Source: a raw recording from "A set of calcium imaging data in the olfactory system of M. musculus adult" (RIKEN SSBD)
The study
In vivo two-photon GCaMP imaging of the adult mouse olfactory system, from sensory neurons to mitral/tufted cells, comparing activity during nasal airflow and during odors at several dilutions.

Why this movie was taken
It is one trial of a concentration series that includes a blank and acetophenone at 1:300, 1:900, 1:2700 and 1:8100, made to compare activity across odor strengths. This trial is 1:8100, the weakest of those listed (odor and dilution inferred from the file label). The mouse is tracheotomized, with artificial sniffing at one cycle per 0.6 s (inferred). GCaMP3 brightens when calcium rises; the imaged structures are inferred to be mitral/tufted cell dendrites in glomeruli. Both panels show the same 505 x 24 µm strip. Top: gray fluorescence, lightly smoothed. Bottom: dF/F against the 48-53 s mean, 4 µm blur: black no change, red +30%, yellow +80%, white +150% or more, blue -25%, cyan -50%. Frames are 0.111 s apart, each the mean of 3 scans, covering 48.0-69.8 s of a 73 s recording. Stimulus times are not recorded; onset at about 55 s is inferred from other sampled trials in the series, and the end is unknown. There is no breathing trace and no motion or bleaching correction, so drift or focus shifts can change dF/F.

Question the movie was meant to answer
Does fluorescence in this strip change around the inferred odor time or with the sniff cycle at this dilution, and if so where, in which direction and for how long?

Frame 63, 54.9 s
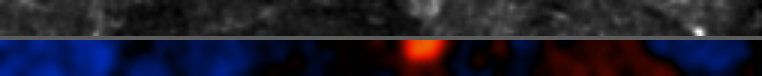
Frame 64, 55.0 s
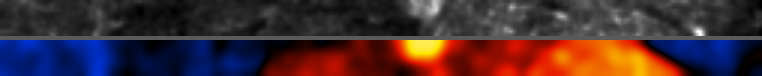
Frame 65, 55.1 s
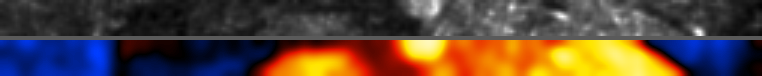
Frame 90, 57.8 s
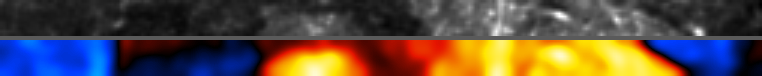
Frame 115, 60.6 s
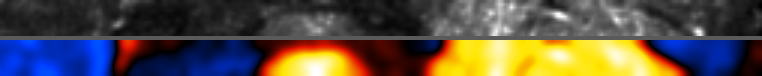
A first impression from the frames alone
Odor removes the airflow rhythm from the left-end tufts, and the signal settles to a flat floor. In the frames, the left end swings about 8% either side of baseline before odor, then sinks to a nearly constant 20-25% low with only 1-2% sniff ripple, and regains full swings after 61.6 s while sniffing continues. Loss of rhythm together with a mean well below the normal troughs suggests that resting fluorescence contains accumulated airflow-driven calcium, so the floor may be close to the undriven level. Inference: the odor may block the airflow drive itself, either at sensory neurons (odor antagonism) or by presynaptic inhibition, rather than subtract a constant current. Subtraction that silences spiking could look the same.

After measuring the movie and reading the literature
Odor nearly silences one glomerulus's sniff rhythm
In one patch of one mouse's olfactory bulb, a smell removed more than four fifths of the calcium pulse that each puff of nasal air normally produces, and the signal sank to nearly the same low level in all four odor trials, roughly as far as expected if most sniff-driven calcium simply stopped building up.

The test that would decide this, stopping nasal airflow without odor, is not in the files opened, and sensory input to this glomerulus was not imaged here. What follows concerns one glomerulus in one mouse.

The left end of the strip rises and falls with each artificial sniff. When acetophenone arrives at about 55 s the next pulse fails to appear, calcium decays within about a second, and the signal stays low for five to six seconds. The reader's numbers hold: amplitude about 7% before and 1.2% during, mean -23%, full swings afterwards. The gray panel gives -47% for the same drop, probably because of detector offset, so the true percentage is unknown. The same happens in 4 of 4 odor trials, with 83-89% of the rhythm lost and floors of -45 to -47% in gray, and not in the 1 blank. Excited glomeruli keep pulsing, so airflow continued. Display, averaging and motion do not explain it. The rhythm is not fully gone: a small ripple remains, least at the strongest odor.

Does the floor lie where sniff calcium alone would leave it? Approximately. A model in which sniff transients simply stop follows the data fairly well. Adding steady drive that odor also removes worsens the fit in 4 of 4 trials. Yet a component of opposite sign improves it in 4 of 4, so the model is imperfect and the floor may lie above the undriven level. Two checks I first counted as support do not hold up. Across 52 blocks, drop and sniff amplitude are hardly related once resting brightness is removed. Other regions share the ratio of drop to lost rhythm only where most rhythm is lost; the right end falls by more than its lost rhythm explains. So summed sniff calcium is a likely main source of the drop, not a proven sole source, and the floor is not shown to be free of firing.

The preferred mechanism, a block of input, is untested. Suppression starts in the same sniff as neighbouring excitation and ends within one or two sniffs of it, and that excitation is nearly saturated over these dilutions. Receptor block, presynaptic inhibition and lateral inhibition all allow this. In PMC8059884, the nearest paper I opened, suppressed output usually came with less glutamate, which tilts slightly towards lost input.

Suppressed glomeruli, summation between sniffs (PMC3610170) and airflow-dependent resting calcium (PMC13116878) are known. What is left as new is small: a nearly dose-independent floor measured together with the lost rhythm, in one glomerulus. The probable source paper could not be read and may report it.

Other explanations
(a) Postsynaptic or lateral inhibition silencing spiking. For: begins in the same sniff as neighbour excitation and ends within one or two sniffs of its decay; neighbour excitation is nearly saturated over these dilutions, so a common floor is expected here too. Against: published suppressed output usually comes with reduced glutamate (PMC8059884). About 0.45 as a mechanism.
(b) Suppression also removing a separate steady drive. Against: worse fit in 4 of 4. For: right-end regions fall more than their lost rhythm explains, and broadly phased drive was not modelled. About 0.2.
(c) Incomplete suppression, with the floor above the undriven level. For: residual ripple, and better fit of the negative component in 4 of 4. About 0.35; it overlaps with the main explanation.
(d) GCaMP3 nonlinearity hiding small sniff transients at low calcium. Not excluded, about 0.25 as a contributor.
(e) Motion or focus. Against: absent in the blank, all 52 blocks fall, neighbours rise. Under 0.03.
(f) Airflow loss during odor. Against: excited glomeruli pulse on. Under 0.03. The blank may carry a valve stimulus, since x 195-250 responds about 54-62.5 s.
(g) Display or averaging. Mean of 3 scans lowers a 0.6 s rhythm equally before and during odor, so it cannot create the loss; smoothing and gamma do not (drop/amplitude lost is 3.4-3.9 with gamma inverted, 3.7-4.2 without). The narrow strip cannot show whether the whole glomerulus or only this slice is suppressed. Under 0.02 as a cause.

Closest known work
Nearest: PMC8059884 (passages opened), glutamate and calcium on mitral/tufted tufts. Same: odor pushes some glomeruli below baseline, usually with less glutamate, with receptor inhibition among the causes named. Differs: in the passages read, no common floor over dilutions and no accounting of the drop by lost sniff transients.
PMC3610170 (passages opened): sniff-triggered responses summed to predict fluorescence. Same: temporal summation between sniffs. Differs: used there for rises.
PMC13116878 (passages opened): nostril plugging lowers resting glomerular calcium. Differs: awake mice, no odor-blocked rhythm in the passages read.
PMC11908152 (passages opened): decreasing and non-monotonic dose responses in mitral/tufted glomeruli. Differs: suppression there grows with excitation; here it is nearly flat.
PMC7335155 (passages opened): antagonism and inhibitory responses in sensory neurons; not acetophenone on airflow drive.
PMC7378796 (passages opened): sniff-locking without odor and inhibitory odor responses; no pedestal analysis in the passages read.
PMC6597857 (passages opened): suppression depends on baseline activity and is commoner at faster inhalation.
Left as new: in one glomerulus, a nearly dose-independent floor measured together with the lost sniff rhythm.

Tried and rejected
Motion, clipping, duplicate frames, airflow loss, gamma and averaging were rejected as causes. My earlier use of drop against sniff amplitude across blocks as support is withdrawn: partial correlation is -0.01 to 0.31. My earlier claim of a shared drop/amplitude ratio in other glomeruli is narrowed to regions that lose most of their rhythm. My earlier statement that the sniff-only model needed nothing more is corrected: it excludes a removed tonic component under that kernel but is itself improved by a negative one. Dose and onset timing cannot separate input block from lateral inhibition. A first fit returned no output and was rerun.

